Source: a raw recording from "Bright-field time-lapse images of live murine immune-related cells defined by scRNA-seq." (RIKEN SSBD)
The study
The depositors filmed single live mouse cells, then isolated them with an automated cell picker and assigned each cell's type by single-cell RNA sequencing. One set covers three cell lines (T cell, leukemia, hematopoietic progenitor); the other, to which this file belongs, covers primary peripheral blood mononuclear cells (CD4+ T, CD8+ T and B cells).

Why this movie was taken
It is one of many recordings pairing a cell's bright-field appearance over time with its sequenced type; it was not chosen for a particular event. The cell is listed as a primary CD4+ T cell. No treatment, stimulus or control is recorded; medium, temperature and substrate are unknown. Imaging is greyscale transmitted light (Nikon Ti2-E, 20x), one focal plane, with no reporter: brightness is optical contrast and depends on focus. There are 30 frames, 1 min apart, 0 to 29 min. The single panel is a 32 x 32 µm crop, enlarged 4x to 0.08 µm per pixel (originally 0.32), with fixed contrast and no averaging or dropped frames. The crop appears to be re-centred on the cell, so travel cannot be measured and surroundings may shift. Any other cell in view is of unknown type.

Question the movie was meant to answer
What do the shape, outline and internal texture of this cell look like over 29 minutes, and do they change?

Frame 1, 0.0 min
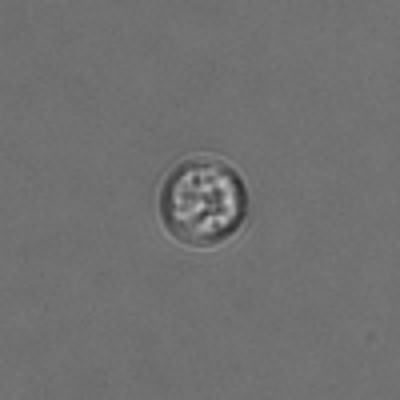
The cell is a small primary mouse lymphocyte, identified by sequencing as a CD4+ T cell, and it begins the recording rounded and alone. It spans about 7 µm, the size expected of a resting rather than an enlarged, blasting T cell, though size alone cannot establish activation state. In resting T cells generally, a nucleus packed with clumped heterochromatin fills most of the volume, leaving a thin shell of cytoplasm with a few mitochondria and a centrosome. An actin cortex under the membrane, tethered by ERM proteins, holds the cell round and supports short microvilli. When chemokine or antigen signals and adhesion arrive, that cortex is remodelled, and the cell polarises into a leading edge and a trailing uropod.

Here the outline is smooth and nearly circular, with no lamellipodium, uropod or bleb, so the cortex appears evenly tensed and the cell unpolarised. The mottled interior probably reflects chromatin clumps overlaid with organelles, but without a label and in one focal plane the two cannot be separated. The intact edge and textured interior give no obvious sign of lysis. With no stimulus recorded, the movie asks whether this cell keeps its round form and internal texture over 29 minutes, or begins to remodel them.

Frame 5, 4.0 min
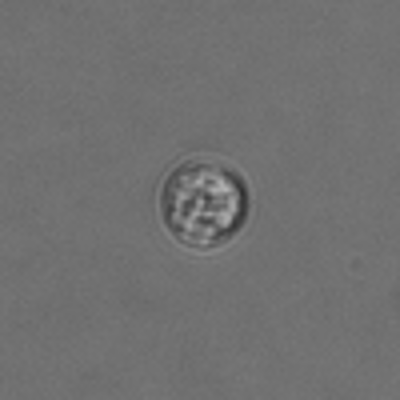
The T cell keeps its rounded, unpolarised form while its internal pattern changes from minute to minute. Its diameter stays near 7 µm and its margin puts out no lasting protrusion; the slightly angular side at 3 min is gone by 4 min. The cortex therefore appears to hold its shape, with no sign of spreading or of a leading edge and uropod.

Inside, no individual clump or granule can be followed reliably between frames. Heterochromatin clumps in lymphocytes generally do not rearrange this widely within a minute, so if they make much of the mottling, the whole cell or its nucleus is probably turning and presenting new faces. A faint speck and the fixed background pattern shift past the cell together by about 6 µm over these 4 min, so it is the cell that travels, at roughly 1–3 µm per minute. A loosely attached sphere could roll that far passively, without motility. Organelle movement and small focus changes could also contribute, so the changing texture does not by itself show activation.

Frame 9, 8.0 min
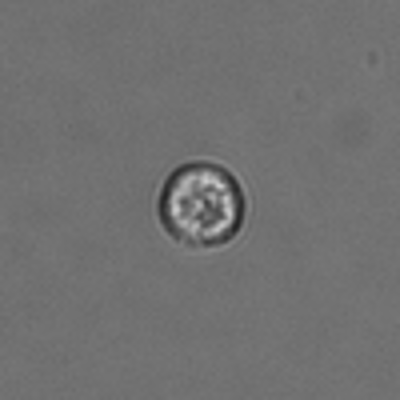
The T cell remains rounded and unpolarised while it is carried or rolled faster across its surroundings. Three specks shift together past it by nearly 6 µm between 7 and 8 min, about twice the distance of each of the previous three minutes. Over these 4 min the cell separates from one speck by about 14 µm, mostly in one direction. The specks keep their spacing and stay in step with the fixed background, so they mark the dish or optics rather than particles carried by moving fluid.

T cells elsewhere can crawl this fast, but usually with a leading edge and uropod. This cell's width stays near 7 µm, and its slightly pointed side at 6 min does not persist, so passive displacement fits better. A sphere this size rolling without slipping would turn roughly 45–90° each minute, enough to explain the changing texture, though sliding in a slow current would look the same from outside.

The stronger, more even rim at 8 min probably reflects a height or focus change, since the cell does not shrink measurably.

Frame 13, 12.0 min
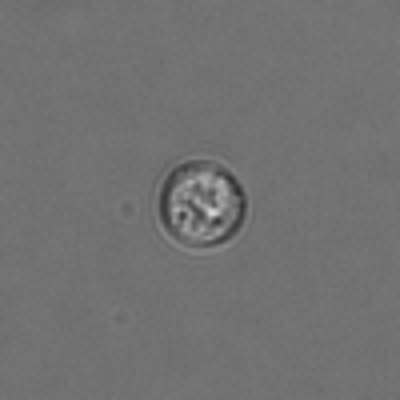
The T cell is still round and unpolarised, yet it now travels faster than at any earlier time, about 9 µm between 8 and 9 min and 12–14 µm in each of the next three minutes, always in much the same direction. Primary T cells can crawl at about 13 µm per minute under chemokine (PMC2845813), but crawling T cells generally need a front and rear, and this cell shows neither. Passive carriage by a current or down a slope, by rolling or sliding, remains the better reading.

Its slight departures from roundness last no longer than before. One side draws to a blunt point at 9 min, a weaker corner lies on the opposite side at 10 min, and the outline is nearly circular again at 11 and 12 min, with the width still close to 7 µm. A leading edge would be expected to persist or grow. If the cell rolls without slipping it would turn by 150–230° each minute, so an uneven cell could bring a bump in and out of profile, though a brief, local slackening or contraction of the actin cortex would look much the same.

The two compact dark spots inside at 12 min could be chromatin clumps or organelles, and cannot be traced to 11 min. The weaker rim at 12 min is probably a focus change, with no sign of blebbing or lysis.

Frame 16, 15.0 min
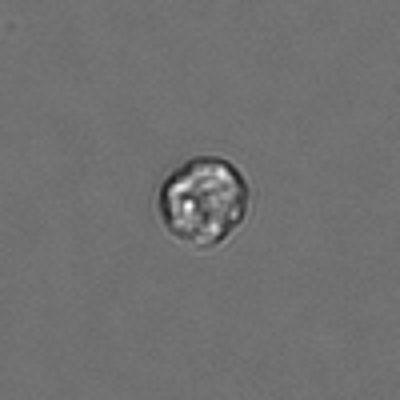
The T cell now departs from its round form more clearly than before, and its actin cortex is probably being remodelled. It is nearly circular at 12 and 13 min. At 14 min a shallow bulge with a weak rim swells on one side, and by 15 min that side is a firmer-edged lobe, with indentations on either side. A bleb that swells and then regains its cortex would look like this, as would local contraction beside it. A turning, uneven cell seen at a new focus is still possible. The width stays near 7 µm, and the bulge does not face the direction in which the cell is travelling, so it is not acting as a leading edge.

The cell is carried about 9 and 11 µm in the first two of these minutes, then only about 5 µm between 14 and 15 min, as its surface loses its smoothness. It may be meeting more resistance from the dish or beginning to adhere, or the flow carrying it may be easing. Two dark spots at 12 and 13 min lie in roughly similar places, but the rest of the interior does not match, so rolling is not excluded. Whether the lobes persist will help separate blebbing from polarisation.

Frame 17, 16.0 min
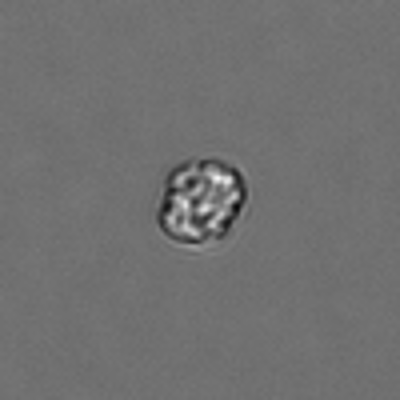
The T cell moves further from a sphere just as its travel nearly stops, and its cortex becomes more unevenly shaped, with no single front or rear. It shifts only about 1.6 µm in this minute, against roughly 9–14 µm per minute between 8 and 14 min, so it may have begun to adhere or settle, or the flow carrying it may have slackened. The movie reports no adhesion, so the link with the shape change is a guess.

The indentations of 15 min do not simply relax: by 16 min the outline has several shallow lobes separated by notches, and the body is slightly drawn out along one diagonal, roughly 7.5 µm against just under 7 µm across. Lobes on several sides fit patchy actomyosin contraction or membrane ruffling better than one bleb swelling and retracting, so I now favour the single-bleb reading less. Early polarisation is possible, but would need one axis to persist and a leading edge to form.

The rim is thinner and interrupted, and the interior shows sharper, coarser mottling; the brightest spot of 15 min cannot be traced. A focal plane cutting surface folds, or turning on the spot, could produce much of this, so the gaps do not show a ruptured membrane. The cell has neither swollen nor lost its internal contrast, as a lysing cell would.

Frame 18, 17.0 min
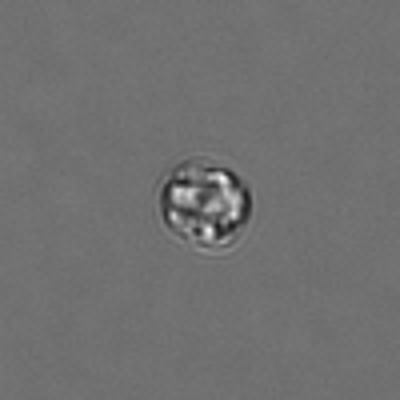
The T cell loses its diagonal elongation and returns to a nearly round overall outline, about 7.2 µm in both directions, which weakens the early-polarisation reading. Its surface remains uneven, though. Two shallow caps with faint rims now lie on roughly opposite sides, each bounded inwardly by a darker line, and the larger is paler and less textured than the body.

That is how small blebs can look: pressure lifts membrane off the actin cortex, cytosol fills the gap before organelles do, and the old cortex may persist at the base. Blebs in other cells swell within tens of seconds (PMC9337749) and retract over 1–2 min (PMC4632591), so one-minute sampling could catch different ones each time. I favoured a single bleb less at 16 min, but repeated blebbing at several sites is now as plausible as patchy contraction or ruffling.

The cell shifts by only about 1 µm in this minute, so rolling along the dish explains less of the change than before. Turning on the spot could still bring lobes above or below the focal plane, and the dark bands inside may be folds seen face-on. Internal contrast persists, so there is no sign of lysis.

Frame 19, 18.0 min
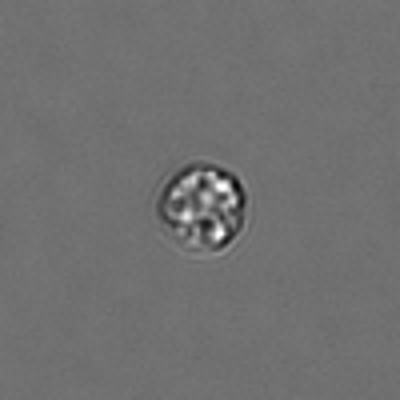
The T cell has lost the larger of its two surface caps within a minute, as a small bleb would if actin and myosin reassembled beneath its membrane and drew it back. Where that pale cap lay at 17 min, the margin is now a smooth, continuous, firm-edged arc. On the opposite side a weak-rimmed, paler region remains, set off by a notch and displaced around the edge from the 17 min cap. It could be the same lobe moved by rotation, or a new bleb.

Repeated blebbing at changing sites therefore gains some support, but no cap has been followed through both swelling and retraction. The two dark internal bands have given way to scattered spots. The cell stays within about 0.7 µm of its place on the dish, so it hardly rolls, but it may have turned on the spot or shifted in focus, which could also hide a cap. The cell remains about 7 µm across, with no lasting long axis, leading edge or uropod, and its retained internal contrast gives no sign of lysis.

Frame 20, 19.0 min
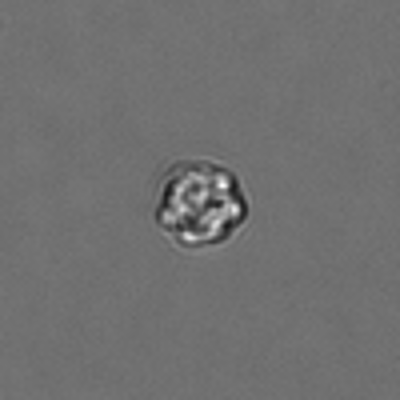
The T cell's surface becomes lobed again within a minute, so its cortex is probably still switching between smooth and uneven states rather than settling. A pale, weak-rimmed cap now stands on the side that had a smooth, firm edge at 18 min, with a darker line at its base, as expected of a fresh bleb. On the opposite side, the broad weak-rimmed region has given way to a narrower, firmer-edged lobe, which could be a bleb regaining its cortex and drawing in.

Shallower lobes flank these on both sides, so patchy actomyosin contraction probably contributes, squeezing the surface between bulges. The cell again stays within about 0.6 µm of its place, so rolling along the dish is unlikely to have made the lobes. Turning on the spot remains possible because the internal pattern has also changed, and the bright spots within several lobes may be lens effects of the curved surface rather than organelles.

The cell measures about 7.4 by 7 µm, with no leading edge or uropod. Blebbing can also accompany early apoptosis, but the cell shows neither the shrinkage nor the fragmentation that would support it.

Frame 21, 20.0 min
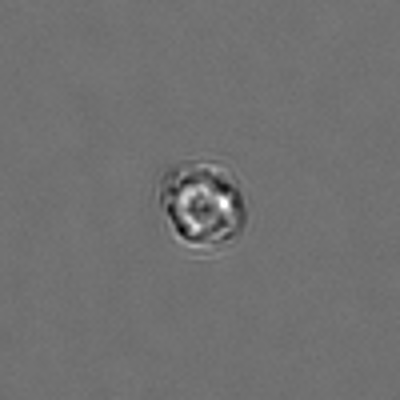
The T cell looks rounder, about 6.8 µm across in both directions, and begins to travel again, moving about 3.5 µm after four minutes of hardly moving. The firm-edged lobes on its flanks no longer project. They may have been drawn in by a contractile cortex, or the cell may have turned or changed height so that they lie out of focus.

A pale, weak-rimmed fringe now borders the head of the old cap and extends around much of the margin, outside a broken dark ring. This could be membrane lifted off the cortex at several sites, with the ring marking the bleb bases or the denser nuclear region. However, the wider diffraction fringes outside the cell and the concentric bright band within point to a change in height or focus, which could produce much of the same pattern. Rim strength alone is therefore weaker evidence for new versus retracting blebs than I suggested at 19 min.

The slight narrowing is too small, and too dependent on focus, to indicate apoptotic shrinkage. No fragments, leading edge or uropod appear.

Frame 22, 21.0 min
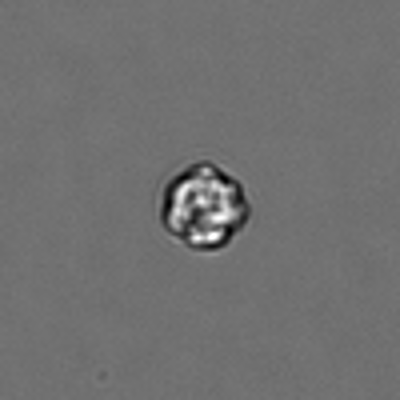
The T cell's surface is clearly lobed again, so its cortex is probably still unevenly tensed rather than settling into a sphere. A broad, firm-edged cap now projects between two notches, a blunt peak stands roughly opposite, and a smaller corner lies on one flank, while the other flank stays smooth. Contraction at the notches could squeeze out the cap. It could equally be a bleb that has regained its cortex, since cytoplasm pushed into either would look much the same.

The sharp, nearly continuous rim makes membrane lifted off around much of the edge at 20 min less likely. That pale fringe, and perhaps some of the rounding, were probably due to height or focus, so the lobes may have been hidden rather than drawn in.

The cell moves another 3.4 µm, and its internal pattern has changed too, leaving rotation possible. It spans about 7.1 by 7.3 µm, with no leading edge, uropod, fragments or sign of lysis.

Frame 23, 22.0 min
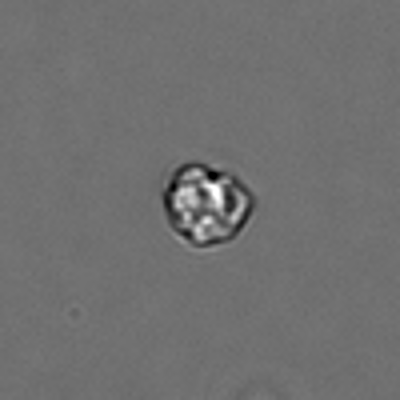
The T cell reshapes its surface again while it moves about 5 µm across the dish, its largest step since 14 min. Rolled without slipping, a cell this size would turn by nearly a right angle. Yet two bulges seem to stay near their old positions, which, if the matches are right, favours local cortical remodelling in a cell that slides or crawls rather than rolls. The broad cap of 21 min has flattened into a low, angular margin, as expected if it were drawn in. Opposite it, the blunt peak now appears as a wider, rounded lobe between two very dark notches, and the small flank corner as a larger, straight-sided point. Cytoplasm displaced by contraction in one region could be filling bulges elsewhere.

The notches may be furrows tightened by actomyosin, though refraction at a fold would darken them too. The dark crescent beneath the flank point could be old cortex at a bleb base, a fold or the nuclear margin. The internal pattern is unrecognisable from 21 min, so tumbling that presents new lobes cannot be excluded.

The cell measures about 7.3 by 6.7 µm, and the point must persist before it suggests polarity; it does not lie squarely in the direction of travel. No fragments or swelling appear.

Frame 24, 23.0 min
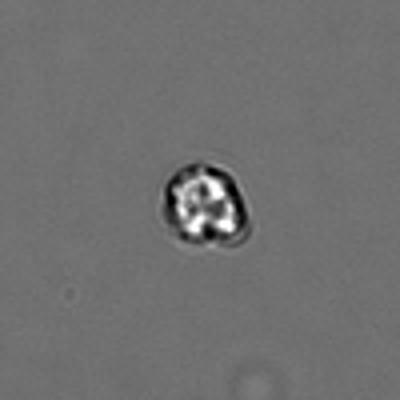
The T cell has probably pushed out a new bleb while its older lobes were drawn in. The flank point of 22 min is gone after one minute, so it was not an emerging front or uropod, and the lobe opposite the former broad cap has merged into a smooth arc. A pale, faint-rimmed cap about 2 µm wide now lies outside the thick dark margin beside a deep notch. This fits membrane lifted off a retained cortex next to an actomyosin-tightened furrow.

Rolling explains this minute less well, because two specks shift only about 1–2 µm relative to the cell. An internal dark spot and its bright neighbour also seem to hold their places, if matched correctly. Turning on the spot could still contribute.

The heavier rim and brighter interior suggest a change in height or focus, which could exaggerate the notch and make the cap partly a fringe. The cell remains about 7 µm across, with no fragments or sign of lysis.

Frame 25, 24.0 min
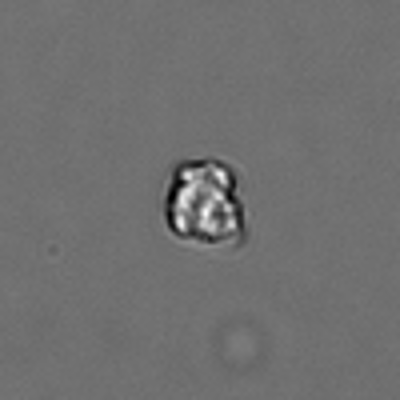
The T cell has probably drawn in most of its 23 min bleb while squeezing out a broader lobe on the opposite side. Only a thin, faint fringe remains where the pale cap stood, consistent with cortex re-forming within a minute, and the deep notch beside it is now shallow. The new lobe, about 5 µm wide and 2 µm high, has a firm rim and sits behind a waist that is sharply notched on one flank and weakly on the other. A band of actomyosin tightening there could push cytoplasm into it, which suits regional contraction better than fresh, weak-rimmed membrane.

Two specks shift together by about 3.5 µm relative to the cell, placing the lobe roughly at the rear of its apparent displacement. That would suit a uropod, but the lobe is new, no clear leading edge faces it, and drift or rolling could move the cell as much. The thinner rim suggests a focus change, so turning may have revealed part of the lobe. No fragments or signs of lysis appear.

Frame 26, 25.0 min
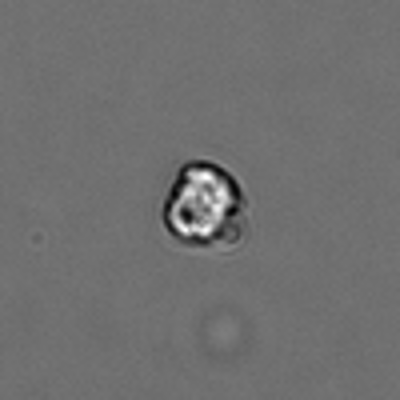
The T cell has probably pushed out a fresh bleb while the broad lobe opposite it merged back into the body. A pale, nearly featureless bulge about 2 µm across, with a thin, rounded rim, now stands beside the faint fringe left at 24 min. It lies between two dark patches at its base, as expected where membrane lifts through a weakened stretch of cortex and cytosol enters ahead of organelles. Reappearance near the same site suggests a persistently weak patch, although the 23 min bleb may only have been partly hidden by focus rather than drawn in, as I suggested.

The lobe's waist survives only as a shallow dent on one flank, so a uropod is now less likely. Two specks shift together by about 1.7 µm relative to the cell, placing the bleb toward the front of its apparent displacement. Bleb-led crawling is possible, but drift, rolling or re-centring could account for this. The new dark internal spot could be an organelle or a fold. The body keeps its contrast and firm rim, and no fragment is clearly separate, so neither lysis nor apoptosis is established.

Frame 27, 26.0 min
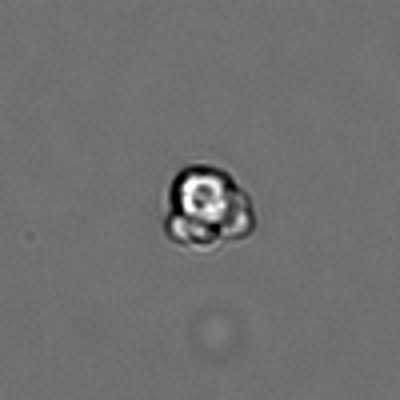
The T cell is now blebbing more strongly than at any earlier point, with three lobes crowded on one side of a smooth, thick-rimmed body. The largest lies where the pale bleb stood at 25 min. It is about 4 µm long, with a firmer rim and brighter contents, as expected if the bleb widened, filled with cytoplasm and began rebuilding cortex. The other two, each about 2 µm wide, project from a side that was nearly smooth a minute ago. The rounded body is only about 5 µm across while the whole cell still spans about 7 µm, so contraction there has probably squeezed cytoplasm through weakened cortex on the opposite side.

Two specks shift by only about 0.6 µm, so rolling past them explains little, though turning in place could have exposed some lobes. Clustered lobes could mark early polarity, but apoptotic blebbing is now a more serious possibility than I allowed earlier. The lobes still adjoin the body, and nuclear condensation cannot be judged from its bright ring and dark centre, which may be lens effects.

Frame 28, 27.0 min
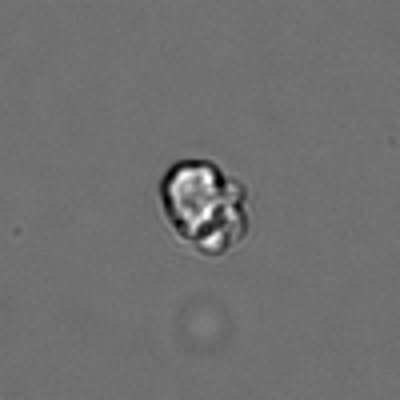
The T cell keeps its blebs clustered on the same side for a second minute while remodelling individual lobes, so that region of cortex is probably persistently weak. Two specks shift together by only about 1 µm and the smooth, thick-rimmed side moves almost equally with them, making rolling or whole-cell turning a weaker explanation for this minute.

One small lobe seems to have merged into the body, which lengthens from about 5 to 6 µm, as expected if its cortex re-formed and drew it in. The largest lobe now appears as a weak-rimmed knob and a thin-edged crescent, beside a bright lobe about 2 µm wide. A dark double band across their base could be old cortex or an actomyosin-tightened furrow, though overlapping lobes refract similarly.

The sustained asymmetry suits either a blebbing, uropod-like pole or apoptotic blebbing. The crescent's rim fades at one end, probably out of focus, and no clearly detached fragment or swelling settles the choice.

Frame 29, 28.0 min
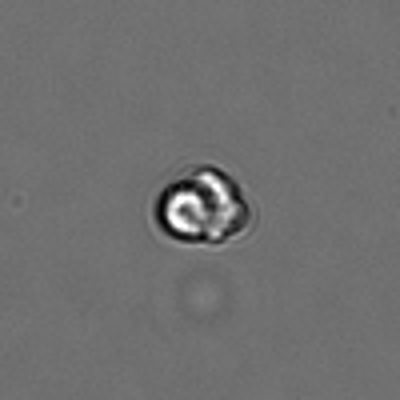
The T cell keeps its blebs confined to one pole for a third minute, so its cortex is probably now persistently uneven, contracted around a smooth body and weak at the other end. The body draws back from about 6 to 5 µm across. Beside it a broad, firm-rimmed lobe about 4 µm long bulges out with bright contents, as expected if cytoplasm was squeezed into it and its cortex was rebuilding. The bright lobe and weak-rimmed crescent of 27 min are gone, leaving a small bump and a grey, faint-rimmed bleb on the same pole.

That pole has swung by roughly 45°, so turning may account for part of this exchange. Three specks shift together by about 2.3 µm, placing the blebs to the side of the cell's apparent displacement, so they act as neither leading edge nor trailing uropod. Apoptotic blebbing remains possible, but every lobe still adjoins the body.

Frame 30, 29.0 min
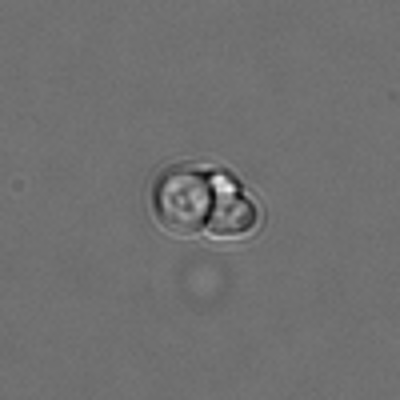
The T cell ends the recording with a clear waist, a rounded body about 5 µm across on one side and the pole that has blebbed since 26 min on the other. It measures about 8.3 by 5.6 µm, its longest yet. The blebbing pole still has two parts, set apart by a notch in the outline: a small bright knob next to the body and a larger, rounded, finely mottled lobe about 3.5 µm wide. The grey, faint-rimmed bleb of 28 min has probably become that larger lobe, gaining a firmer rim as organelles and cortex enter, while the broad bright lobe has shrunk to the knob. A dark band crosses the waist, perhaps a cortical constriction or a refracting fold. The cell moves only about 1.3 µm, so rolling explains little.

The body's bright ring has given way to a finely mottled disc about 4 µm wide, possibly the nucleus, so that ring was largely a lens effect. The weaker contrast probably reflects focus, though early membrane leakage could contribute. A constricted, polarising cell and apoptotic blebbing remain unresolved; the outline encloses slightly more area than before, so the shrinkage expected of apoptosis is not seen. Division is unlikely without prior growth. Over 29 minutes the cell has changed from a smooth sphere to a persistently asymmetric, blebbing shape.

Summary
A lymphocyte's shape reflects the balance between internal pressure and its membrane-anchored actomyosin cortex: even tension holds it round, while local weakening or contraction lets it bulge. This CD4+ T cell stayed a nearly smooth sphere about 7 µm across from 0 to 13 min while it travelled across the dish, at 1–6 µm per minute until 8 min and 9–14 µm per minute from 8 to 14 min. It had no front or rear and its texture changed every minute, so it was probably rolled or carried by a current rather than crawling. At 14–15 min it slowed and one side bulged; from 15 to 19 min it moved less than 2 µm per minute, and by 16 min shallow lobes and notches surrounded it. From 17 to 24 min it alternated between rounder and lobed forms, as expected of repeated blebbing, patchy contraction or both, though turning and focus changes hid or mimicked some events. A clear pale bleb appeared at 25 min. From 26 min lobes stayed clustered at one pole, and by 29 min a body about 5 µm wide joined a two-part lobed pole across a dark waist. No lasting leading edge, clearly detached fragment, shrinkage or obvious lysis appeared.

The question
The movie answers the question partly. Shape and outline clearly change: compare the smooth circle at 0 min, the notched outline at 16 min, the thin-rimmed bleb at 25 min and the waisted, roughly 8.3 by 5.6 µm cell at 29 min. Texture changes too, from mottling at 0 min to a bright ring around a dark centre at 20 min and separately mottled body and lobe at 29 min. However, round T and B cells in sister recordings also change texture every minute, and one focal plane and possible turning prevent those patterns being assigned to chromatin or organelles. The cause also stays open: cortical remodelling is likely, but early polarisation, stress and apoptosis are not separated, and one cell cannot represent CD4+ T cells.

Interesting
1. Surface instability began at 14–15 min, just as the cell's fast travel ended. The cell may have started to adhere, and contact may have triggered cortical remodelling; equally, a lobed cell may roll less easily, the flow may have slackened, or accumulating stress or early apoptosis may have coincided. I am confident of the timing, not the cause. Film cells on adhesive and non-adhesive surfaces with controlled flow and light dose, with annexin V, a caspase reporter and a membrane-impermeant dye.

2. Blebs remained at one pole from 26 to 29 min, while the cell moved only about 1–2 µm per minute. This suggests a persistently weak cortex there, perhaps an emerging uropod-like pole. Another CD4+ T cell from the same plate looked different, elongating at times to a narrow tail or a finely ruffled end, so this cell's smooth, rounded lobes are not a typical crawling shape. I am moderately sure of the asymmetry and unsure of polarity. Film F-actin, myosin and ERM reporters in 3D at seconds per frame, then inhibit ROCK or myosin II.

3. At 29 min a dark waist separated a body containing a mottled disc, about 4 µm wide, from a mottled lobe. The disc may be the nucleus, held behind a contractile constriction while cytoplasm fills the lobe. My confidence is low, since a fold could refract similarly. A live DNA dye with membrane and myosin markers would show whether it is.

